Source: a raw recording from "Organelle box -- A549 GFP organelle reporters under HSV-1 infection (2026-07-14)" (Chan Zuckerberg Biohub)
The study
Live A549 human lung adenocarcinoma cells, each well carrying one GFP organelle marker, are left uninfected or given mCherry-tagged herpes simplex virus 1 (HSV-1) at MOI 3 and filmed on a spinning-disk confocal. For this marker there are 32 infected fields (wells C3, D3) and 18 uninfected fields (A3, B3).

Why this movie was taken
It is one field of this systematic collection, not chosen for what it shows; virus was added. Top left: GFP, labelled ATG101 (autophagosome formation sites), but the name is doubtful: the pattern matches EDC4 (P-bodies) on other plates, so lines may have been swapped. Top right: label-free phase, one plane. Bottom left: viral mCherry, which fills infected cells, one plane. Bottom right: Hoechst (DNA), one plane. Seven frames, at 0, 3, 6, 9, 12, 15 and 18 h after virus addition; 0.351 µm per pixel. GFP is a maximum projection that may not span the cells' depth. Fluorescence has gamma 0.7 and fixed contrast; the brightest parts can saturate. Bleaching, drift and focus are uncorrected. Cells can move, divide or detach unseen between frames.

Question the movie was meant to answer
Do the GFP pattern, cell shape, nuclear DNA and viral mCherry signal change over 18 h after virus addition, and if so when and in which cells?

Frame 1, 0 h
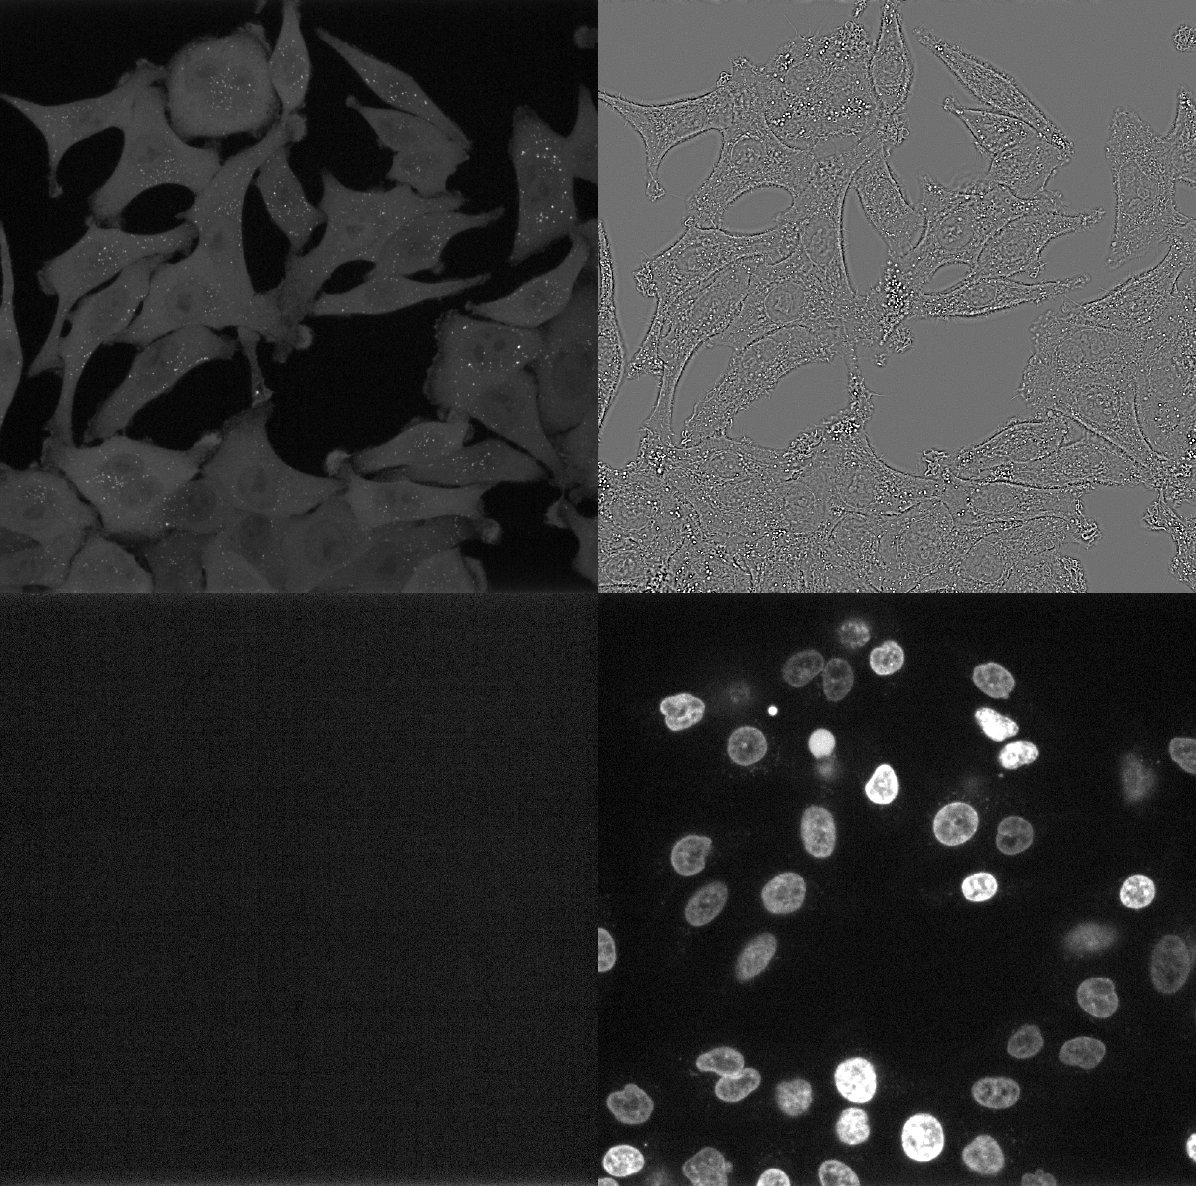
These A549 cells are an adherent lung epithelial line, and at virus addition they look like a working, uninfected culture. They are spread and elongated, with thin extensions gripping the substrate or touching neighbours, and are packed most tightly along one edge of the field. The GFP-tagged protein sits mostly in a diffuse cytoplasmic pool, with small bright puncta in many cells, and their number and brightness differ from cell to cell. Such dots could be autophagosome formation sites (ATG101) or P-bodies, condensates of untranslated mRNA and decay factors (EDC4); this frame cannot settle which.

HSV-1 normally delivers its capsid to a nuclear pore and releases its DNA inside, where host RNA polymerase II transcribes it in waves. Viral replication compartments then typically displace host chromatin, while viral proteins degrade mRNA and restrain autophagy, so either candidate structure could respond. At MOI 3, about 95% of cells should receive an infectious particle if delivery is random.

No cell yet shows mCherry above background, as expected before viral gene expression. Most nuclei are oval with textured chromatin and dark nucleoli. Several are smaller and brighter, probably reflecting DNA content, compaction or dye uptake, and a few condensed bodies may be dying cells that predate any viral effect.

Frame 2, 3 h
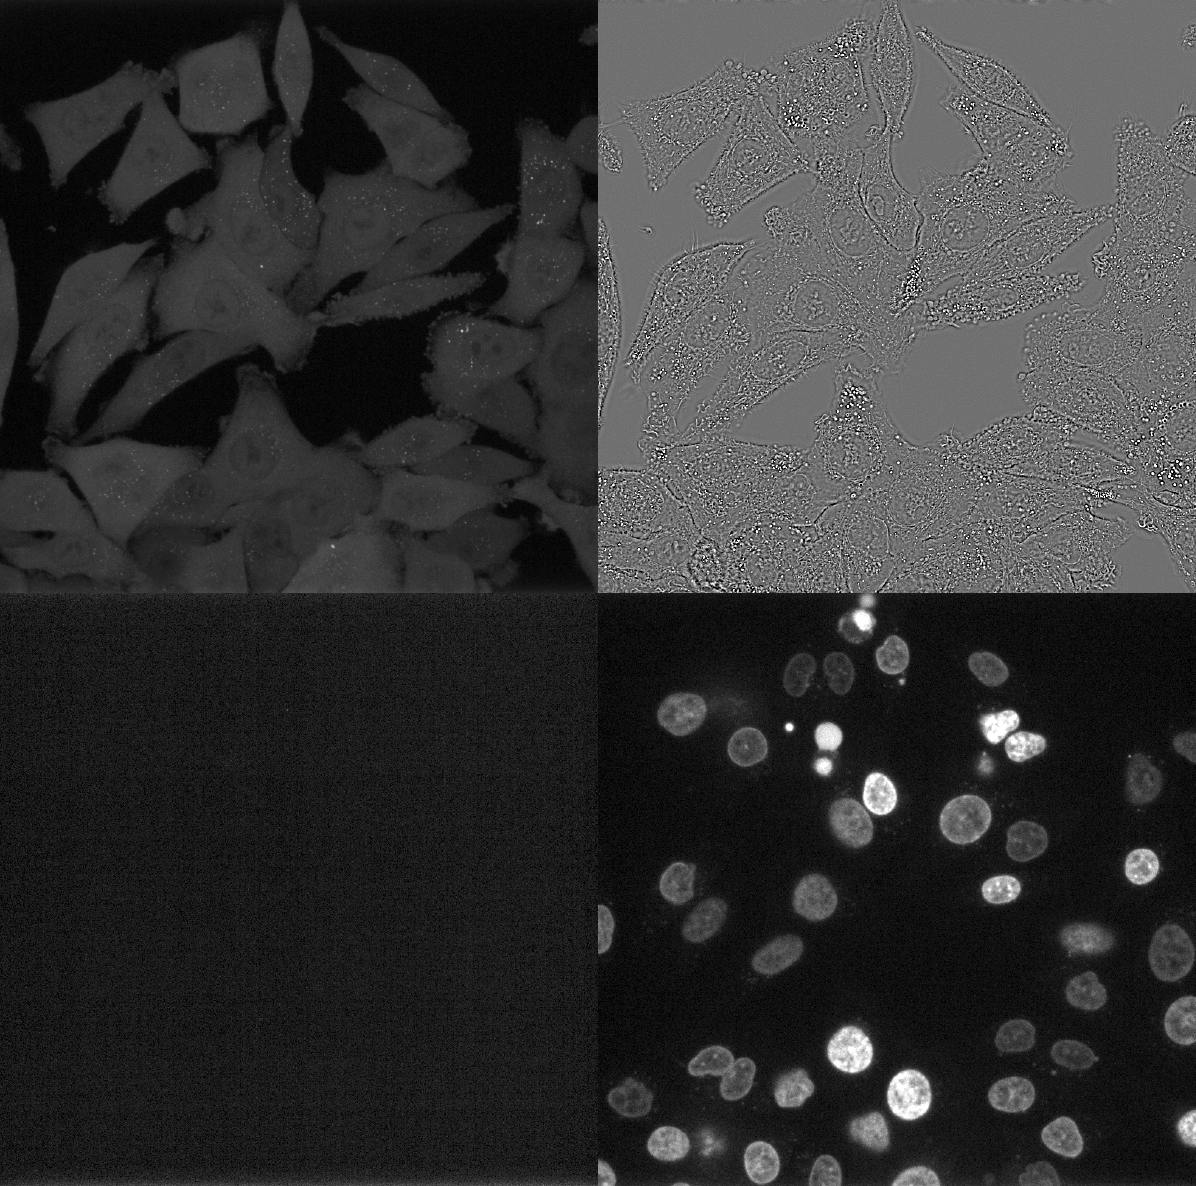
The cells remain alive, attached and motile, but the GFP-tagged protein is now less concentrated in puncta. Clear dots per cell-covered area fall by about 40%, most visibly in the large cell among the upper group, while a cell near the opposite side keeps bright ones. The diffuse cytoplasmic pool dims only about 10%, so the protein has probably dispersed rather than been lost, although focus could also hide small dots.

This early loss need not be viral. Two uninfected fields lose dots just as steeply over the same 3 h (about 40 to 45%), so recovery from handling or fresh medium is the simpler explanation, whether the dots are P-bodies or autophagy sites. Any added effect of incoming HSV-1 vhs protein, which degrades mRNA, cannot be seen here.

Several cells have drawn in long extensions and become more polygonal, and neighbours have rearranged, which fits ordinary migration as well as early infection. Nuclei look somewhat smoother, but uninfected nuclei smooth similarly and median nuclear area has not grown, so this is not evidence of viral chromatin remodelling. No clear replication compartment is visible. No cell shows mCherry yet; the reporter has not accumulated detectably, which does not exclude viral entry or early transcription.

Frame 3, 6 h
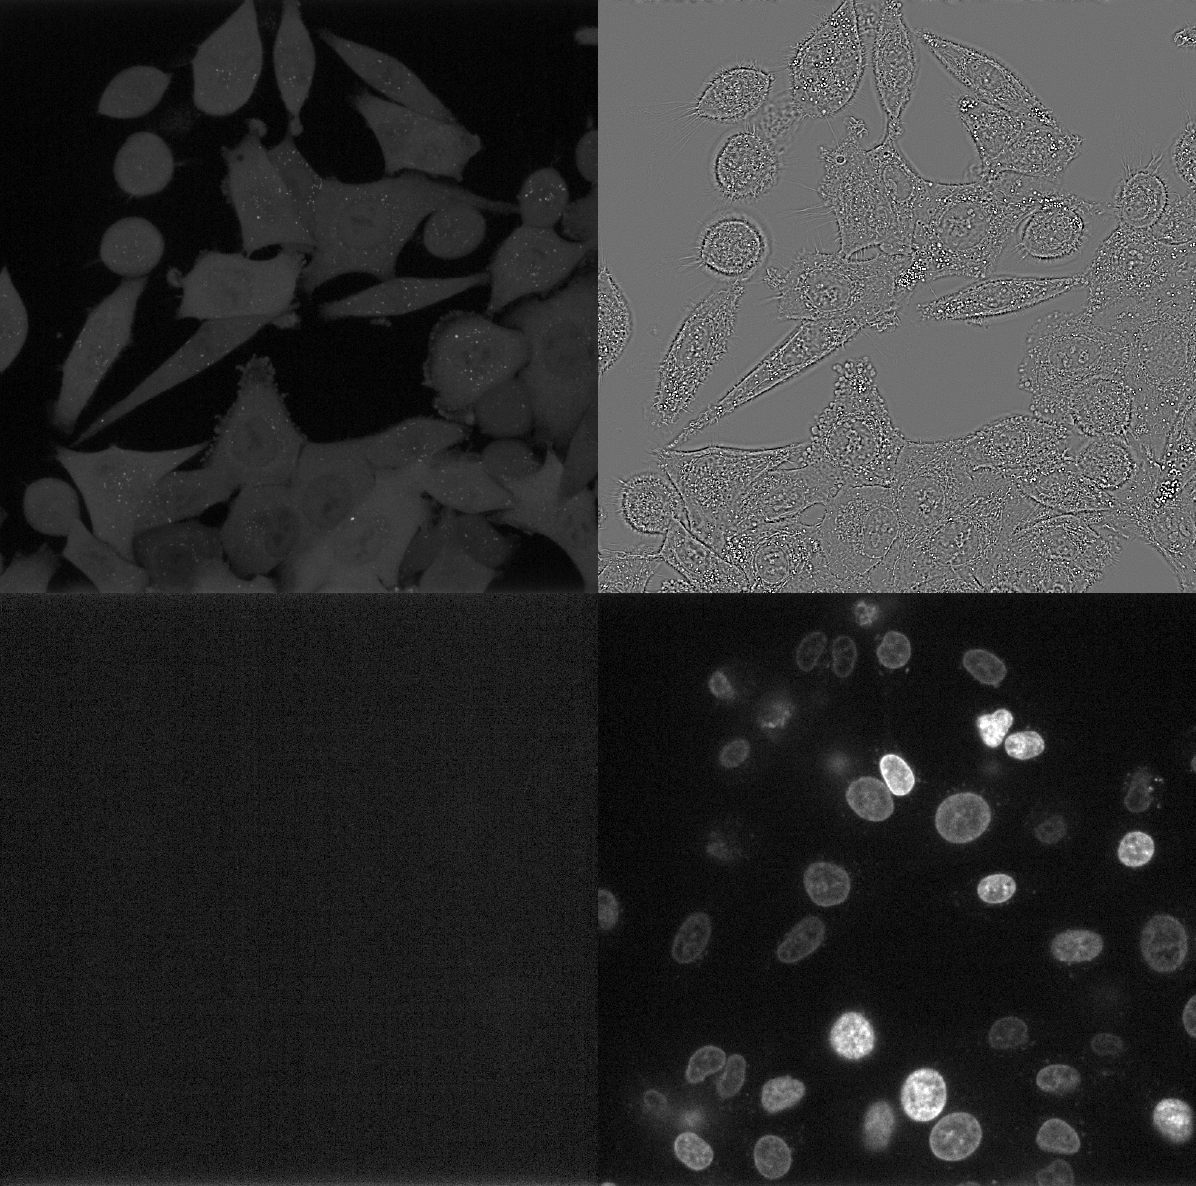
Many cells are now losing their grip on the substrate and rounding up, the clearest change so far. At least six, including a row at the sparse edge and several among spread neighbours, have become compact discs. Some trail fine retraction fibres, and others have narrowed to spindles, so the cell-covered area drops from about 66% to 53% of the field. Uninfected fields spread further over the same interval, and their occasional round cell is mitotic. Rounded cells here show no obvious mitotic chromosome plates. Their nuclei look small, faint or blurred, probably partly because lifted nuclei leave the single imaging plane. HSV-1 typically causes such rounding by remodelling actin and adhesions, so this is probably early cytopathic effect.

Several spread cells have nuclei with a brighter rim and paler interior, suggesting chromatin moving outward as viral compartments begin to form; other nuclei keep coarse texture. Condensed DNA bodies seen at 3 h are no longer sharp. Blurred DNA glows remain near some of their positions, so at least some dead bodies have probably lifted out of the imaging plane rather than washed away.

GFP puncta remain clear in several cells, at about the 3 h density, so infection is not visibly dispersing them further. mCherry is still undetectable, so the reporter lags behind the shape change.

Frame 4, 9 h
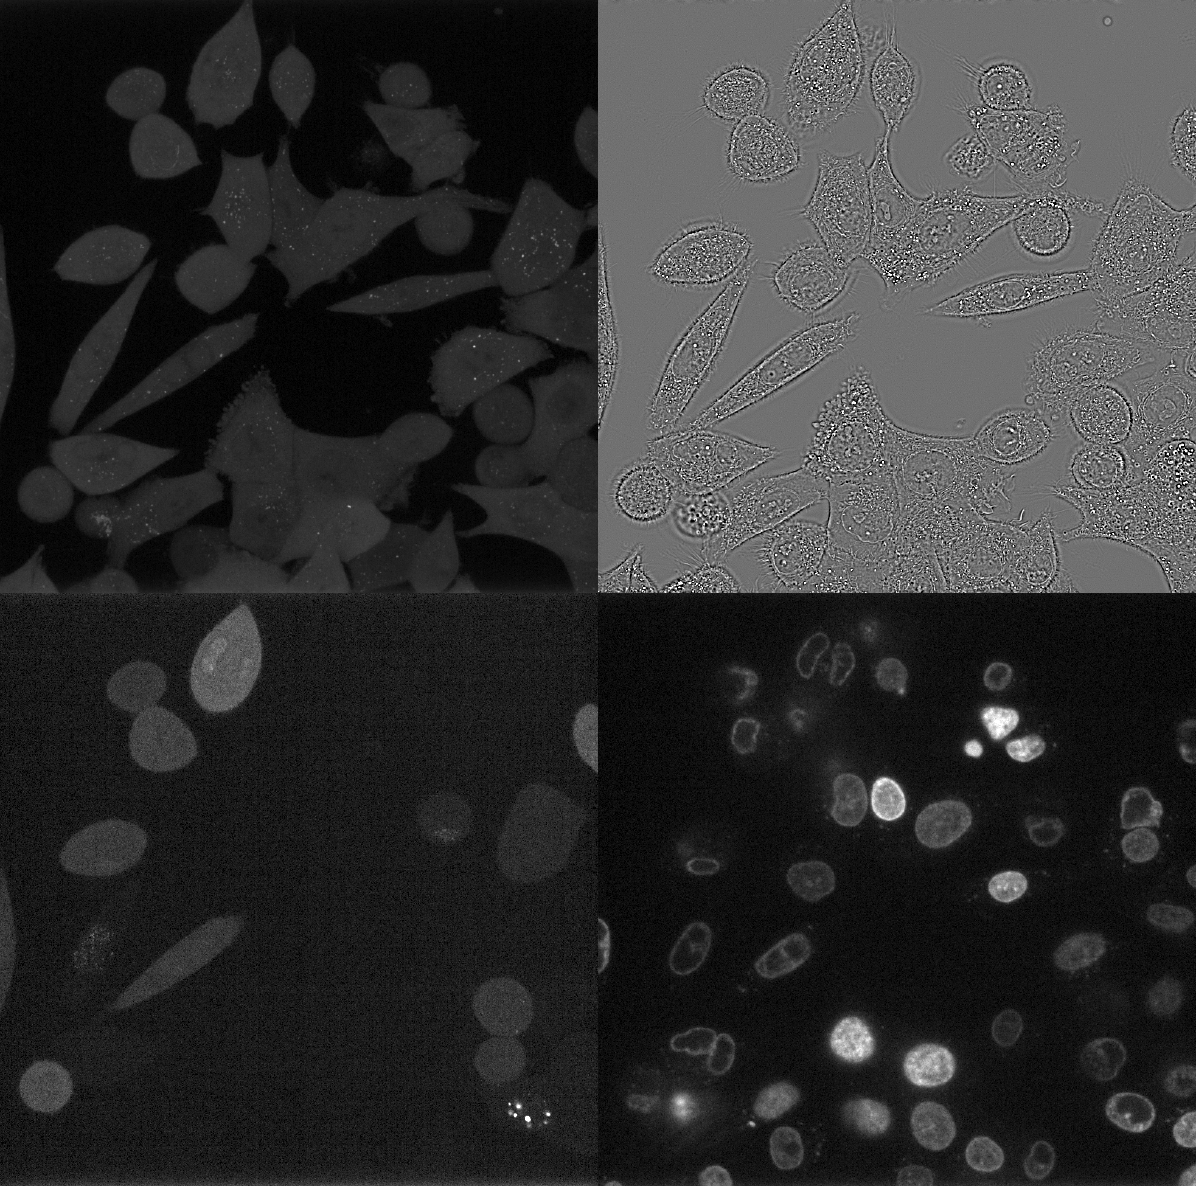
Viral gene expression is now visible: about a dozen cells have clearly accumulated mCherry and a few more are faint. Most are the rounded or spindle-shaped cells at the sparse edge, with a rounded pair in the denser group. This supports reading the 6 h rounding as early cytopathic effect.

Nuclei in many of these cells have a thin DNA rim around a hollow interior, the expected result of growing viral replication compartments pushing host chromatin outward. In the brightest mCherry cell, which has two hollowed nuclei, mCherry is brightest over nuclear areas, probably in or near those compartments. A newly rounded cell in the upper separate group has a hollow nucleus but no mCherry, so chromatin displacement can precede detectable reporter. In one spindle mCherry appears only as faint nuclear grains, and intense dots lie over a hollow nucleus beside the rounded pair, probably viral protein gathering inside nuclei. Spread cells with textured nuclei mostly lack mCherry.

Two neighbours that were separate at 6 h, one rounded and one spread, now share a single outline with two nuclei, one already hollow. They have probably fused, though overlap is possible. This weakly mCherry-positive cell keeps prominent GFP puncta. Puncta are sparse in several rounded mCherry cells, and in one of the upper rounded pair the GFP-tagged protein also forms a thin curved fibre. Two small granular bodies with condensed or blurred DNA, one by the upper separate group and one at the sparse edge, look like dead cells. Blurred DNA already lay near both at 3 h, so they may not be new deaths.

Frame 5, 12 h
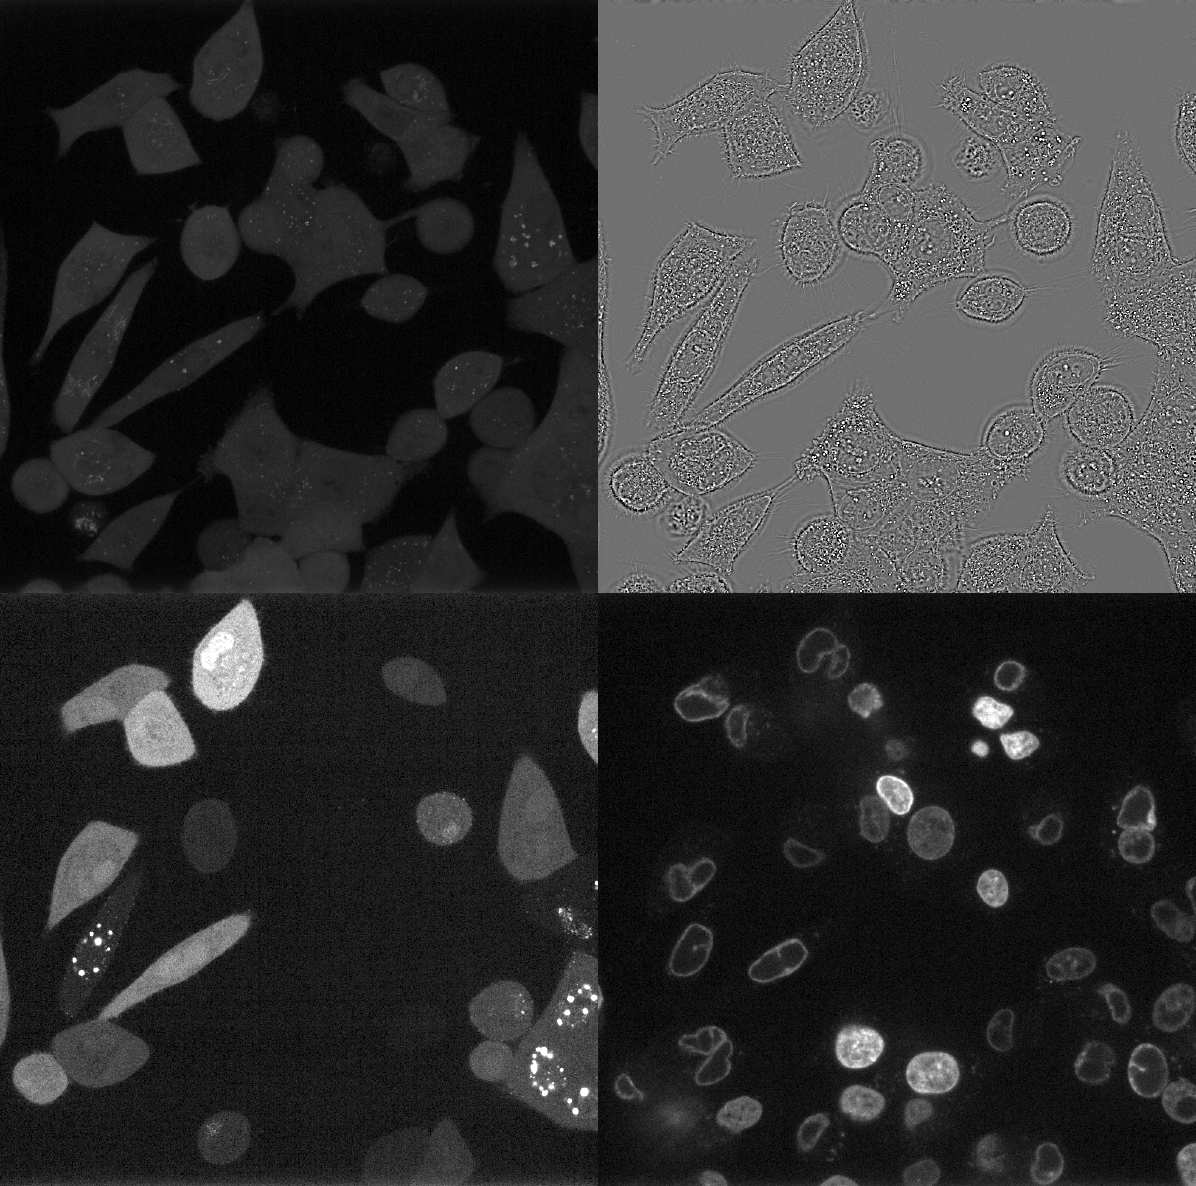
The infection is moving into strong late expression: mCherry is brighter in nearly all cells that already carried it and has appeared in several more. Two patterns are now clear. Most positive cells fill diffusely, with enrichment over nuclei in several, including both nuclei of the tall punctate cell. One spindle cell and a large spread cell instead concentrate mCherry in intense foci over or just inside the rims of hollow nuclei. The spindle's faint nuclear grains at 9 h have become fewer, larger foci. These could be viral protein or capsid assemblies; some fluorescent fusions to the capsid protein VP26 aggregate this way in nuclei [PMC3432071], but this virus's tag is not specified.

The GFP-tagged protein has also changed form. In the focus-bearing spindle it now makes a fine branching network on both sides of the nucleus, and two strongly mCherry-positive upper cells show short fibres. Comparable networks appear in other infected fields at 9 to 12 h, and none was seen in two uninfected fields, so the protein is probably being redistributed by infection onto a filament or membrane system that this marker cannot identify.

Rounding is not a one-way path: the upper rounded pair and an oval cell have spread again while gaining mCherry, as other cells newly round up. Adhesion therefore seems to be remodelled rather than simply lost.

In the tall punctate cell, GFP puncta are slightly fewer and about twice as large, perhaps through fusion. Several cells with bright, textured nuclei still lack mCherry, so infection remains asynchronous.

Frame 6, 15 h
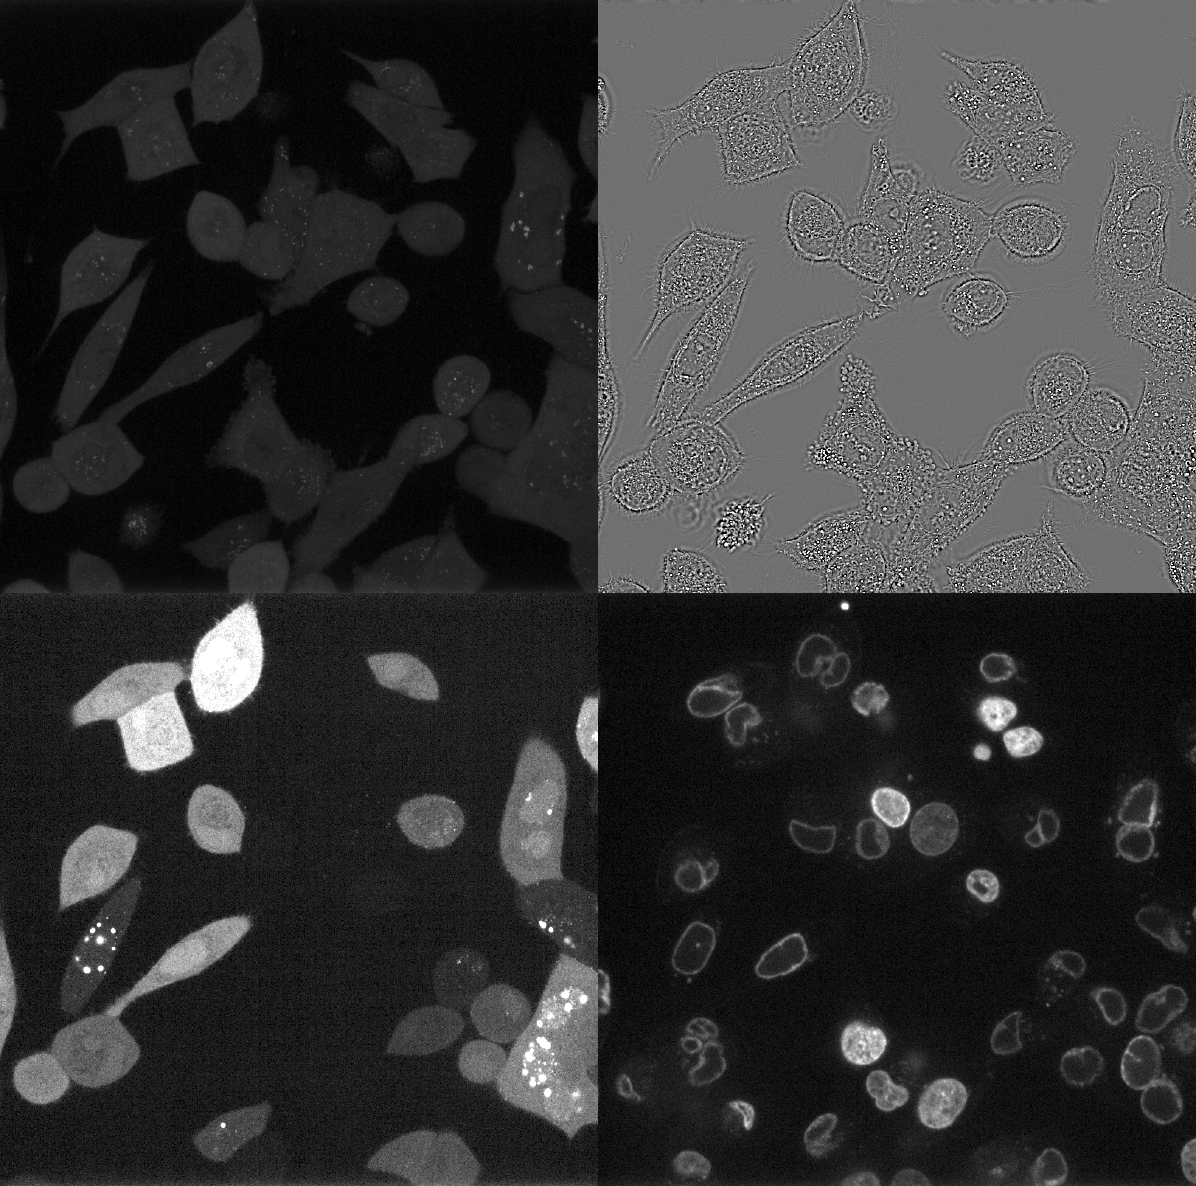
Infected cells are still accumulating viral protein, and slower ones are catching up. mCherry rises strongly in the oval cell and the upper separate cell that were dim at 12 h, and becomes detectable in several others. Two late cells by the central group show the onset itself. In a small oval cell below the group a cavity opens in the bright, textured nucleus as mCherry first becomes barely detectable. In a rounded cell beside the brighter oval one, half the nucleus clears while mCherry is equally faint. Chromatin displacement thus starts close to reporter onset.

In the tall spread cell with large GFP puncta, both nuclei are now hollow and mCherry over them rises to more than twice the cytoplasmic level, with a few foci, so the diffuse and focal patterns can be successive or overlapping. The large focus-bearing cell likewise gains diffuse signal, whereas the spindle keeps its foci with little diffuse increase, perhaps because its expression is stalled or differently balanced.

In the tall cell about 20 GFP puncta have become about nine larger ones, while puncta become clearer in some other mCherry-positive cells. The spindle's GFP network has broken back into scattered dots, so that form was short-lived there.

Near the sparse edge, the granular dead body that has been present since at least 9 h now lies nearer the imaging plane, showing crescent-shaped, condensed DNA; it never carried detectable mCherry. Several central and lower cells with textured or smooth, filled nuclei remain mCherry-negative. Some of them are retracting their edges, so shape change alone does not identify infection.

